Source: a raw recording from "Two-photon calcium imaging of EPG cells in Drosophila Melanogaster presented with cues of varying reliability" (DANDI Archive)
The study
The authors image EPG (head-direction, or compass) neurons in flies given a bright stripe, wind or both as direction cues, to ask how cue reliability shapes the head-direction signal and how cues are combined and learned.

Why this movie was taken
It is one of many recordings across flies and cue blocks. Head-fixed adult female Drosophila (fly 30, 60D05/GCaMP7f) walks on a ball in a final block with closed-loop wind as the only cue, after stripe and wind were paired. Two-photon view of the protocerebral bridge, running across the frame; each half maps the full circle of directions. GCaMP7f brightens with calcium. Top: fluorescence. Bottom: rise above each pixel's 20th percentile in this clip; leftover brain movement also shows. Clip 0 to 59.47 s, 183 frames, about 0.33 s apart; each averages 3 volumes and 12 planes, so depth is lost. Rotated, enlarged, smoothed, motion-corrected in plane; scale not recorded. It is the stretch with most turning among three random ones. Heading, sampled every 1.5 s, stays between -73 and +35 degrees; larger changes: 3-4.5 s (-15 to 29), 15-16.5 s (-56 to 8), 25.5-27 s (-28 to 19), 31.5-34.5 s (13 to -71), 45-46.5 s (-73 to 2), 55.5-57 s (-68 to 8).

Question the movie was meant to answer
Where in the bridge is EPG activity, and does it change as the fly turns with only wind as a cue?

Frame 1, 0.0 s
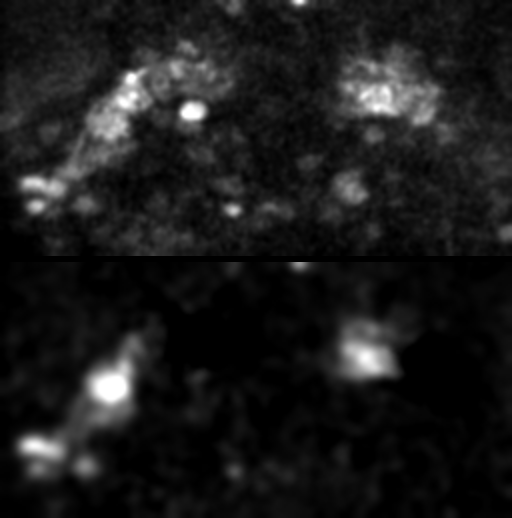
EPG neurons carry the fly's sense of heading. Each takes input in one wedge of the ellipsoid body and sends its axon to one glomerulus of the protocerebral bridge, so a single activity bump on the ring normally appears as two peaks, one per bridge half. In other work, recurrent excitation through PEN neurons and broad inhibition, partly through Delta7 neurons, keep the bump compact; self-motion signals shift it as the fly turns (PMC5440168). EPG neurons are tuned to airflow as well as to visual landmarks (PMC7793622), and visual ring-neuron synapses learn the landmark (PMC12724720). Here the stripe is gone, so the test is whether wind and self-motion alone can move the bump with heading.

The compass already holds a localized state. GCaMP7f shows raised calcium midway along the longer visible arm of the bridge, with a second peak in the opposite half, on the side nearer the midline of its labelled patch; immediate neighbours are moderately raised and more distant glomeruli stay at or below baseline. This fits the expected pair of copies, though one frame cannot show that they move together. Bright spots at the arm's outer end are also above baseline, and may be an active outer glomerulus or nearby neurites or somata. A compact spot below the arm is probably a labelled soma; its fluorescence is at the display limit, so its activity cannot be judged there.

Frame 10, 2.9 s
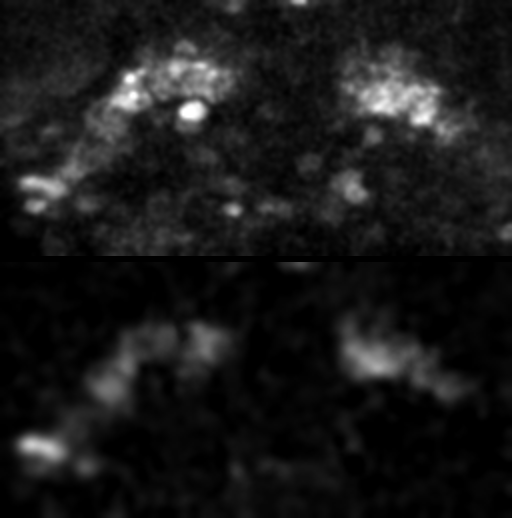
The compass bump weakens in place, then begins to shift along the bridge. Until about 2 s the EPG terminals midway along the longer arm lose some 40% of their calcium rise without a clear change of position. Sampled heading barely changes (0 to -4 degrees), so drive to these EPG neurons is probably falling because the fly hardly turns. By 2.3 to 2.9 s, calcium rises in the glomeruli nearer the midline in that arm, and in the opposite half it spreads outward, away from the midline. Both copies therefore shift the same way across the bridge, as expected when one ring bump rotates, which supports the pairing suggested earlier.

Sampled heading slips from -4 to -15 degrees between 1.5 and 3 s, so the shift goes with a small heading decrease. PEN input is probably pushing the bump, though wind could contribute. The broad, dim profile probably mixes new activity with slowly decaying GCaMP7f signal and averaging across volumes. The outer-end spots fade only slightly, so they either lie outside the bump or follow it slowly.

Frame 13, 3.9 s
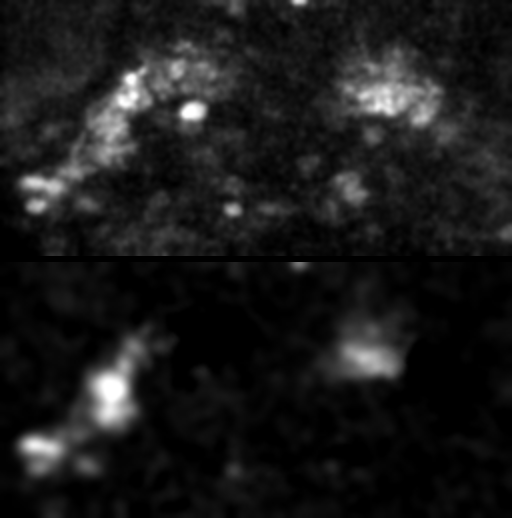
The compass network resolves its broad, dim state into one stronger bump and moves it back. EPG terminals midway along the longer arm gain calcium from 3.3 s, and their outer neighbours follow by 3.9 s. The glomeruli nearer the midline in that arm fall to baseline or below, together with the outer tail in the opposite half, where the remaining peak edges toward the midline. Both copies thus shift the same way, opposite to the shift before 2.9 s.

This occurs during the turn that takes heading from -15 degrees at 3 s to 29 at 4.5 s, so heading increases go with this direction of travel, and the earlier small decrease went with the other. PEN input probably drives the advance and boosts activity, while broad inhibition, perhaps through Delta7, silences the losing wedges. Wind could also favour the winning position. The fading takes about 0.6 s, partly GCaMP7f decay, so the real switch may be faster.

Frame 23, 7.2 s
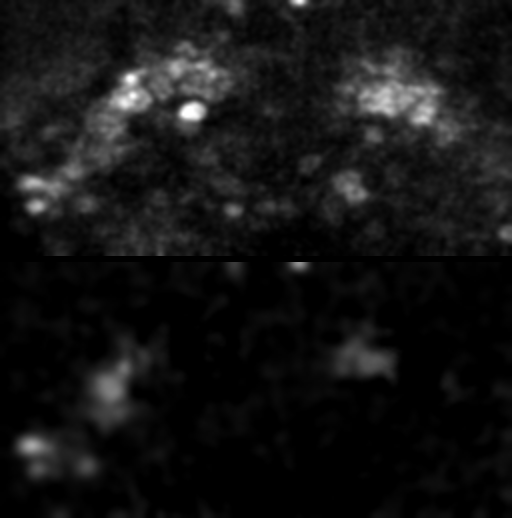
The compass eases back from the extreme of its turn, then keeps its heading estimate but loses strength. EPG terminals midway along the longer arm reach their highest calcium around 4.2 to 4.6 s, fall to about half by 5.6 s, then decline more slowly. The copy in the opposite half weakens more gradually. Between 4.9 and 5.9 s the outer edge of the longer arm's bump fades first, terminals toward the midline recover from suppression, and the opposite copy spreads slightly outward; after that the centre holds.

Sampled heading falls from 29 degrees at 4.5 s to 6 at 6 s, so this small lean matches a real return turn. Heading then stays at 6, and the bump stays put while dimming. GCaMP7f decay could account for part of the steep fall, but the slower decline probably reflects weakening EPG drive. In other work, bump amplitude rises with turning speed (PMC5440168), which fits a fly that has nearly stopped turning; weak wind support is also possible. Some suppressed terminals brighten as the peak falls, arguing against general signal loss. The outer-end spots also decline, but over several seconds, as slow followers of this part of the bump would.

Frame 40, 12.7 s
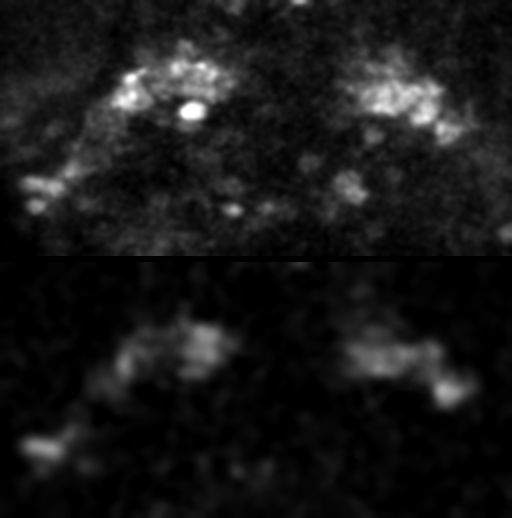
The compass first recovers strength, then rotates. From 8.2 to 10.8 s, EPG terminals midway along the longer arm and their partners in the opposite half regain calcium at their old sites, so the weak bump had kept its position; from about 9.5 s faint activity also reaches toward the midline of that arm. From 11.4 s calcium rises there in earnest, and by 12.7 s these glomeruli dominate, the old peak has largely faded, and a new peak sits at the outer edge of the opposite half's labelled patch. Both copies thus travel the same way, opposite to the shift at 3.3-3.9 s.

Sampled heading drifts from 3 degrees at 9 s to -16 at 12 s and keeps falling, so a reversed bump movement fits the turn. Movement-related drive probably restored the amplitude and PEN input the rotation, though wind may contribute. Residual activity at the old positions is partly GCaMP7f decay or averaging.

The presumed soma brightens from about 9 to 10.8 s. No sideways brain shift accompanies this, so its calcium probably rose, although movement in depth cannot be excluded.

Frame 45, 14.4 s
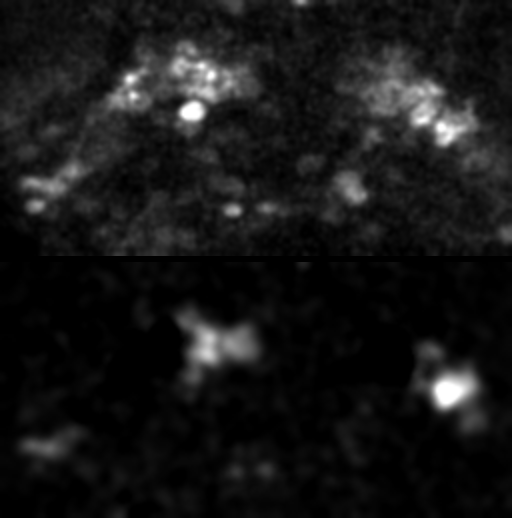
The compass network completes the switch, leaving one compact bump at the new heading. Between 12.7 and 13.4 s, EPG terminals midway along the longer arm and nearer the midline in the opposite half fall almost to baseline, while the new peaks strengthen. Recurrent excitation probably sustains the winning wedges while broad inhibition silences the rest, though GCaMP7f decay blurs the timing.

A slower advance follows. From 13.7 s, calcium spreads to terminals still nearer the midline in the longer arm; by 14.4 s a faint outer extension appears in the opposite half, where the inner shoulder shrinks. Both copies thus keep the same direction of travel, probably because PEN input continues as heading falls from -45 degrees at 13.5 s toward -56 at 15 s. Wind could instead be pulling the bump, and these data cannot separate the two.

The outer-end spots keep dimming after the bump has left the neighbouring part of the arm, which fits slow followers of those mid-arm EPG neurons better than members of the present bump.

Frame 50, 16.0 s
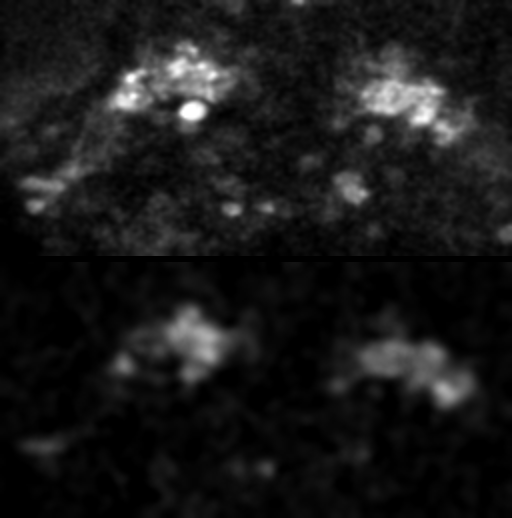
The compass reverses direction, and the bump starts rotating back. Until about 15.0 s the EPG peaks hold their places, so the earlier advance has stalled. The first sign of reversal is rising calcium on the midline side of the strong peak in the opposite half. From 15.4 s this activity spreads further toward the midline, and between 15.7 and 16.0 s the old outer-edge peak drops sharply. In the longer arm, terminals nearest the midline fade and new calcium appears partway out along it by 16.0 s. Both copies therefore travel the same way.

Sampled heading goes from -56 to 8 degrees between 15 and 16.5 s, and the direction matches the 3.3-3.9 s shift, another heading increase. A consistent sign is expected from PEN self-motion drive, but closed-loop wind turns with the fly and predicts the same sign, so it cannot tell them apart. New wedges gain activity before old ones fall silent, so the bump is broad and dim in transit, probably exaggerated by GCaMP7f decay and averaging.

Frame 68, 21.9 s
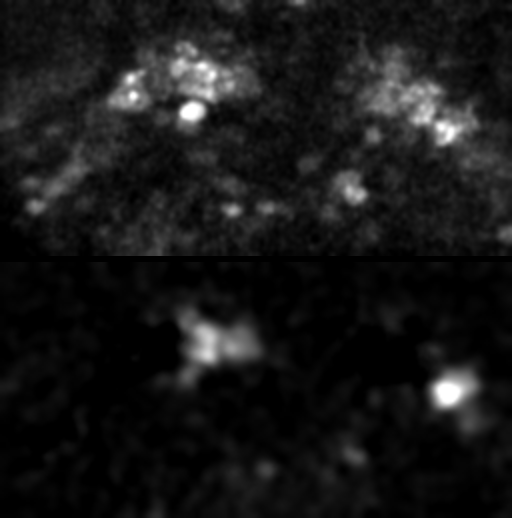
The compass stays broad for several seconds, then collapses into one compact bump. By 17.0 s, EPG activity has moved further outward along the longer arm and toward the midline in the opposite half, where the outer-edge peak almost vanishes. That peak returns weakly by 18.0 to 19.0 s, and both copies sharpen briefly at 19.3 s before spreading again. By 20.9 s terminals near the midline of the longer arm and at the opposite outer edge are winning; by 21.9 s these dominate and the flanking glomeruli fall to or below baseline.

Calcium summed along the bridge at 17-20 s is close to that of the compact bump at 22 s, so activity is spread out rather than weak. The bump also stops short: heading reaches 8 to 10 degrees, yet activity stays nearer the negative-heading sites than it did near 6 degrees at 6 to 7.5 s. A poorly anchoring cue, or rapid switching blurred within frames, could produce this. The collapse follows the fall from 10 degrees at 18 s to -38 at 21 s, so PEN or wind input probably tipped the balance, with broad inhibition silencing the losers.

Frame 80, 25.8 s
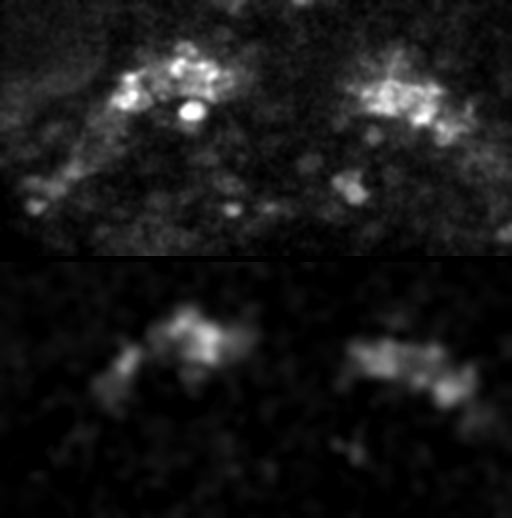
The compass holds one heading for about 3 s, then abruptly rotates away from it. From 21.9 to 25.2 s the EPG peaks stay near the midline of the longer arm and at the outer edge of the opposite half, with only brief leaning to either side. No large turn is listed here, so recurrent excitation and broad inhibition are probably maintaining a well-supported state, unlike the earlier broad one.

Between 25.2 and 25.8 s calcium appears further outward along the longer arm and nearer the midline in the opposite half, while the opposite outer-edge peak drops sharply. Both copies travel the same way, as in the shifts at 3.3-3.9 and 15.4-16.0 s. Sampled heading goes from -28 to 19 degrees between 25.5 and 27 s, a third heading increase with this sign. PEN drive probably starts the rotation, though wind remains possible. The broad profile probably mixes new activity with GCaMP7f decay and averaging, so a sweep and a jump cannot be distinguished.

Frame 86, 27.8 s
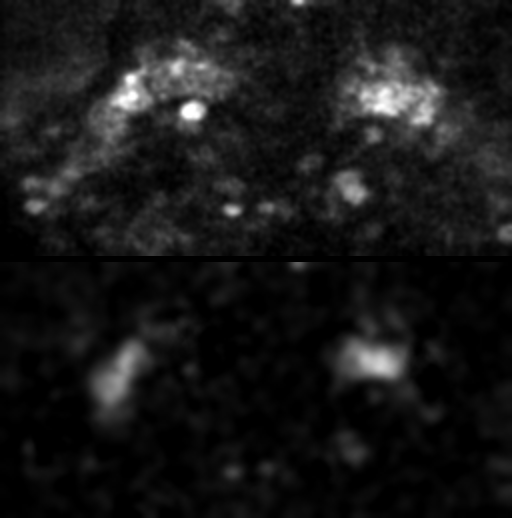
The compass network finishes the turn by handing activity to a new set of EPG neurons. By 26.1 s, terminals midway along the longer arm and just beyond it have gained calcium, as have those nearest the midline in the opposite half. These peaks then hold their places. The old peaks fade where they stand: that near the midline of the longer arm lingers weakly until 27.1 s, then drops to near baseline by 27.8 s, while its outer-edge partner is largely gone by 27.4 s.

This favours a handover over the smooth sweep left open earlier, though a fast sweep before 26.1 s could be missed. GCaMP7f decay alone fits the lingering then sudden loss poorly; two wedges probably competed until broad inhibition silenced the weaker. Heading is 19 degrees near 27 s, and the bump is back roughly where it was near 29 degrees at 4.5 s, suggesting a fairly stable heading map, whether self-motion or wind holds it.

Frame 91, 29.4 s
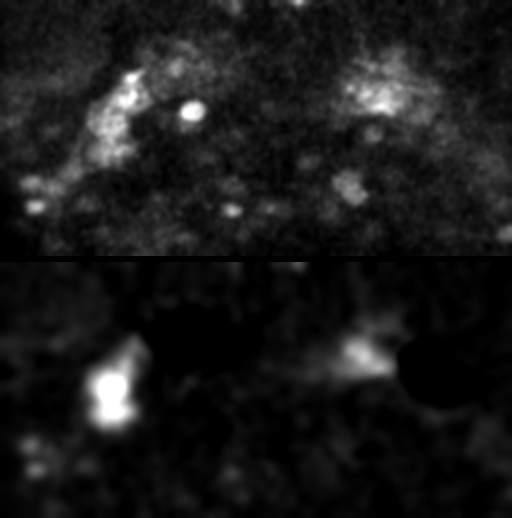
The compass bump first weakens, then becomes much stronger and edges further in the direction of heading increases. From 27.8 to 28.4 s, EPG terminals in both halves lose calcium roughly in place, and faint activity spreads toward the midline of the longer arm. From 28.8 s calcium rises steeply midway along that arm and in its outer neighbours, while the opposite copy shifts toward the midline. Terminals near the midline of the longer arm and at the opposite outer edge fall below their usual low level, so broad inhibition is probably sharpening the bump.

Sampled heading climbs on from 19 degrees at 27 s to 35 at 28.5 s, the highest so far, and is still 27 at 30 s, so the extra shift fits a real turn. PEN drive or wind could carry it, and renewed walking could raise the gain. Only the longer arm's copy brightens strongly: the opposite copy is moving onto the midline edge of its labelled patch and may be partly lost from view. The outer-end spots begin to rise by 29.4 s, as expected if they follow this part of the bump slowly.

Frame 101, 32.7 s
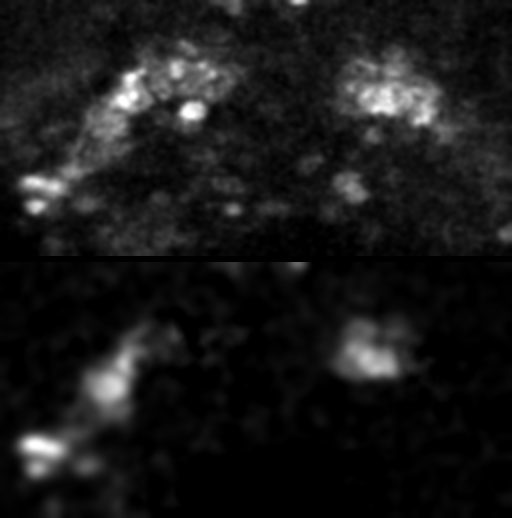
The compass holds its bump for about 2 s, then loosens and begins to rotate back. Until 31.7 s the EPG peaks stay strong and in place, although sampled heading slips from 27 degrees at 30 s to 13 at 31.5 s, so the bump lags or does not resolve this small turn. At 32.0 s the outer part of the longer arm's bump loses calcium first; by 32.7 s its centre has weakened too, and activity extends toward the midline. In the opposite half the copy broadens outward, and previously suppressed outer-edge terminals regain calcium.

Both copies thus begin to move in the direction of earlier heading decreases, as heading falls from 13 degrees at 31.5 s to -36 at 33 s. PEN input probably excites the leading wedges while inhibition on them eases, though wind could contribute.

The outer-end spots brighten steadily from 29.4 to 31.7 s and stay bright as the bump fades. That delay fits neurites or somata accumulating and clearing calcium over seconds as they follow the adjacent EPG activity.

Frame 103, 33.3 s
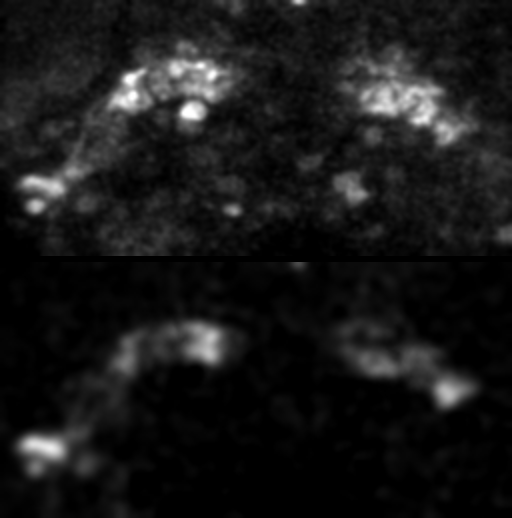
The compass network hands activity to the EPG neurons for the new heading. By 33.0 s, the peak midway along the longer arm has lost much of its calcium, while terminals near the midline of that arm and at the outer edge of the opposite half rise above baseline. By 33.3 s these two sites dominate and the old longer-arm peak is nearly gone. Its partner nearer the midline of the opposite half fades more slowly, and intermediate terminals stay weakly active in both halves.

Both copies again move in the heading-decrease direction, within the 31.5-34.5 s turn. The new peaks grow in place with only a weak bridge behind them, which favours a handover, although averaging could blur a quick sweep. PEN input, or wind, probably recruits the new wedges while inhibition silences the old ones; GCaMP7f decay may prolong the residue.

The outer-end spots barely dim as the nearby bump collapses, so they are not part of the fast bump, but a slow follower of it would behave this way.

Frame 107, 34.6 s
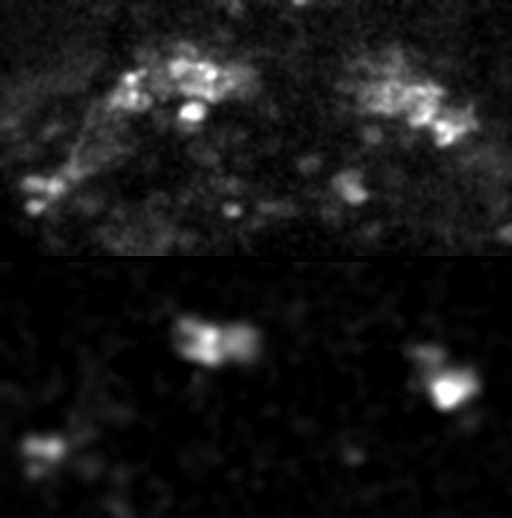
The compass completes the turn and pushes its bump further in the heading-decrease direction. In the opposite half, EPG terminals at the outer edge brighten until about 34.0-34.3 s, while the leftover activity shrinks in order: terminals nearest the midline go quiet first, and by 34.6 s only a small shoulder beside the new peak remains. In the longer arm the midway residue is gone by 34.0 s, and terminals still nearer the midline then gain calcium, forming a clear second lobe by 34.6 s.

That ordered retreat looks more like a moving trailing edge than old peaks fading in place, so the handover proposed at 33.3 s is probably only part of the story. Continued PEN drive probably recruits the leading wedges while inhibition clears the rest, though wind could contribute. Sampled heading is -71 degrees at 34.5 s, and the pattern resembles that at 14.4 s, just before -56 was sampled, supporting a stable map.

The outer-end spots now dim gradually, after the nearby bump's collapse, which fits neurites or somata following activity slowly.

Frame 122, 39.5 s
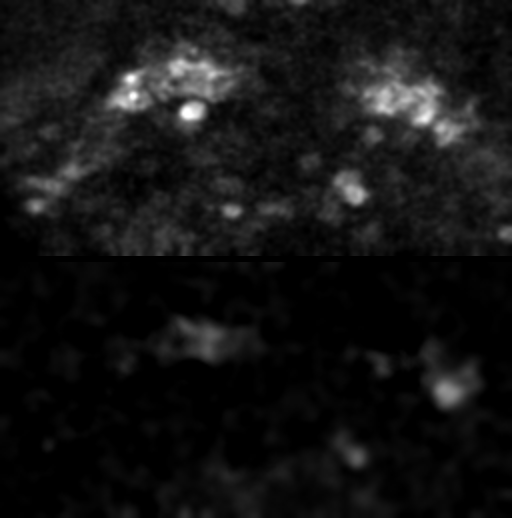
The compass holds one place while the fly turns back a little, then loses strength. From 34.6 to 37.9 s the EPG peaks stay near the midline of the longer arm and at the opposite outer edge. At 36.3 s both copies lean in the heading-increase direction, as sampled heading moves from -71 degrees at 34.5 s to -42 at 36 s. By 37.3 s they are back and compact, with terminals further out in the longer arm strongly suppressed, although heading is sampled at only -45. A quick unsampled turn or a drifting bump could explain this, so position is not a precise readout of heading here.

From 37.9 to 39.5 s both copies fade steadily in place, while previously suppressed terminals further out in the longer arm and nearer the midline in the opposite half recover slightly. Weaker EPG output probably recruits less inhibition, flattening the profile; slower movement or poor wind support could be the cause. A spot below the opposite half stays raised through the fade, arguing against general signal loss.

The outer-end spots decline almost to baseline, unaffected by the sharpening at 37.3 s. That sharpening involved other EPG neurons, and the mid-arm ones beside the spots had been silent since 34 s, so this is the slow decay expected of a follower.

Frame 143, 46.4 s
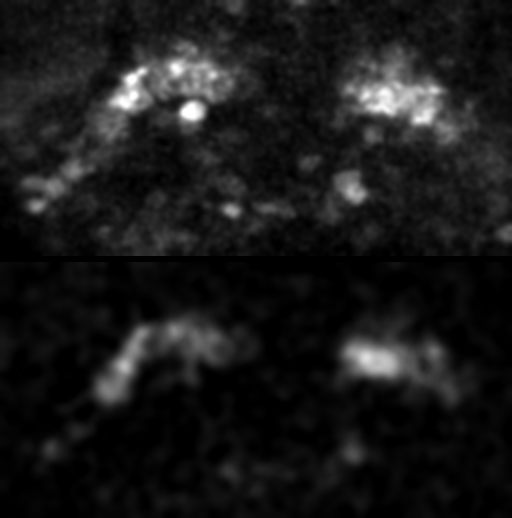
The compass nearly loses its bump while the fly holds its heading, rebuilds it as turning resumes, then rotates with a large turn. At 40.5 s calcium in both halves is almost flat, with faint activity displaced in the heading-increase direction. Sampled heading is -30, -30 and -31 degrees at 39, 40.5 and 42 s, so the displacement fits a heading less negative than before, and the dimming fits a fly that is hardly turning; in other work bump amplitude rises with turning speed (PMC5440168). By 41.8 s EPG terminals near the midline of the longer arm and at the opposite outer edge recover, and they are strong and compact by 43.1 s, as heading starts toward -46 at 43.5 s. Weak residual activity or wind may have preserved the estimate.

At 44.1 s the opposite copy briefly spreads toward the midline, but the bump is compact again by 45.1 s, when heading reaches -73. By 46.4 s calcium dominates midway and further out along the longer arm and nearer the midline opposite, a fourth large heading increase (-73 to 2 degrees) with this direction. PEN drive is probably the cause, though wind remains possible. The old peaks persist dimly, suggesting incomplete inhibition, GCaMP7f decay or averaging; a fast sweep could be missed.

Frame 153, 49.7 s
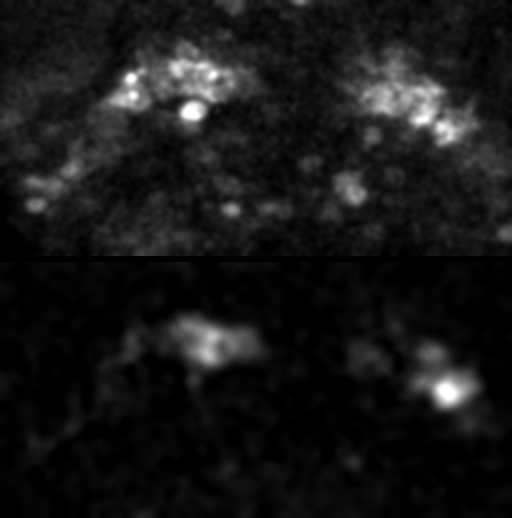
The compass settles at the new heading, then hands its activity back as the fly turns again. By 47.1 s the old EPG peaks near the midline of the longer arm and at the opposite outer edge are gone, so the residue at 46.4 s was brief, better explained by GCaMP7f decay, averaging or late inhibition than by lasting incomplete inhibition. The new bump then holds its place until 48.7 s; its opposite copy slowly loses calcium while the longer arm's copy changes little.

At 49.0 s the former sites regain calcium while the current peaks persist; by 49.7 s they dominate and the rest is nearly silent. This coexistence favours a handover, with inhibition removing the loser within about 0.7 s, though averaging could mask a quick sweep.

Sampled heading falls from 2 degrees at 46.5 s to -20 at 48 s and -49 at 49.5 s, and the new pattern resembles those sampled near -56 and -71 degrees. The shift therefore follows a real turn, probably through PEN drive, with wind also possible. The bump stayed put through the first 20 degrees or so and then moved at once.

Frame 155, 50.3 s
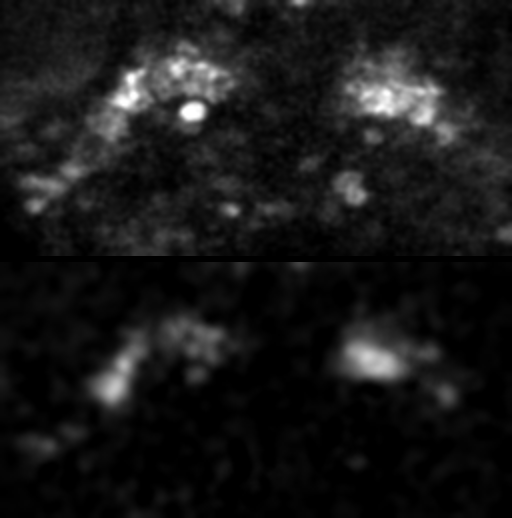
The compass rotates back almost at once, returning activity to the EPG neurons that held it before 49 s. At 50.0 s the peaks near the midline of the longer arm and at the opposite outer edge weaken, while calcium rises midway and further out along the longer arm and nearer the midline opposite. By 50.3 s these sites dominate. The old ones remain as dim residue, probably partly GCaMP7f decay and averaging.

Both copies move in the heading-increase direction, and sampled heading rises from -49 degrees at 49.5 s to -6 at 51 s. The preceding state of about a second was therefore a faithful response to a turn and return, not an error of the bump. PEN neurons probably carried it out and back, though closed-loop wind reversed with the fly and could have contributed.

Old and new peaks coexist, and the new ones grow largely in place, which again favours a handover, though a sweep within 0.3 s would be missed. The rapid return shows that inhibition had not locked the losing wedges out.

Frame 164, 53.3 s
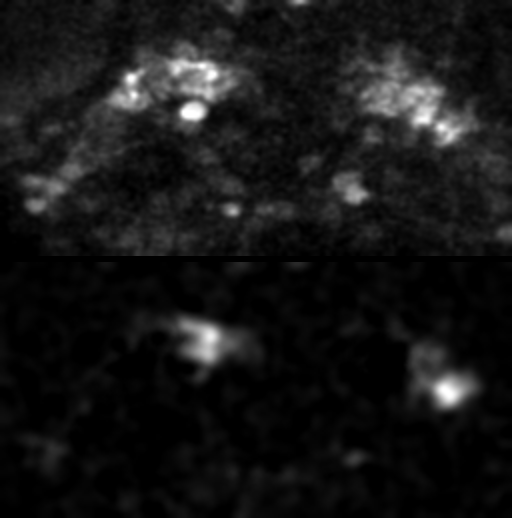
The compass weakens and broadens at one heading, then re-forms a compact bump at another. By 51.0 s the residue of the previous state has mostly cleared, leaving EPG peaks midway along the longer arm and nearer the midline opposite. Both fade until 52.3 s; from 51.6 s activity also spreads toward the midline of the longer arm and outward in the opposite half. By 52.9 s terminals near that midline and at the opposite outer edge are winning. By 53.3 s they are strong and the former peaks have dropped to baseline or below, so broad inhibition has probably silenced them as recurrent excitation built up the winners.

Both copies move in the heading-decrease direction, fitting the sampled fall from -6 degrees at 51 s to -24 at 52.5 s and -47 at 54 s. Heading changes steadily, whereas the bump spreads across both sets of sites and then switches within about 0.6 s. Competition between wedges could turn a smooth turn into such a late switch, with PEN or wind input tipping the balance.

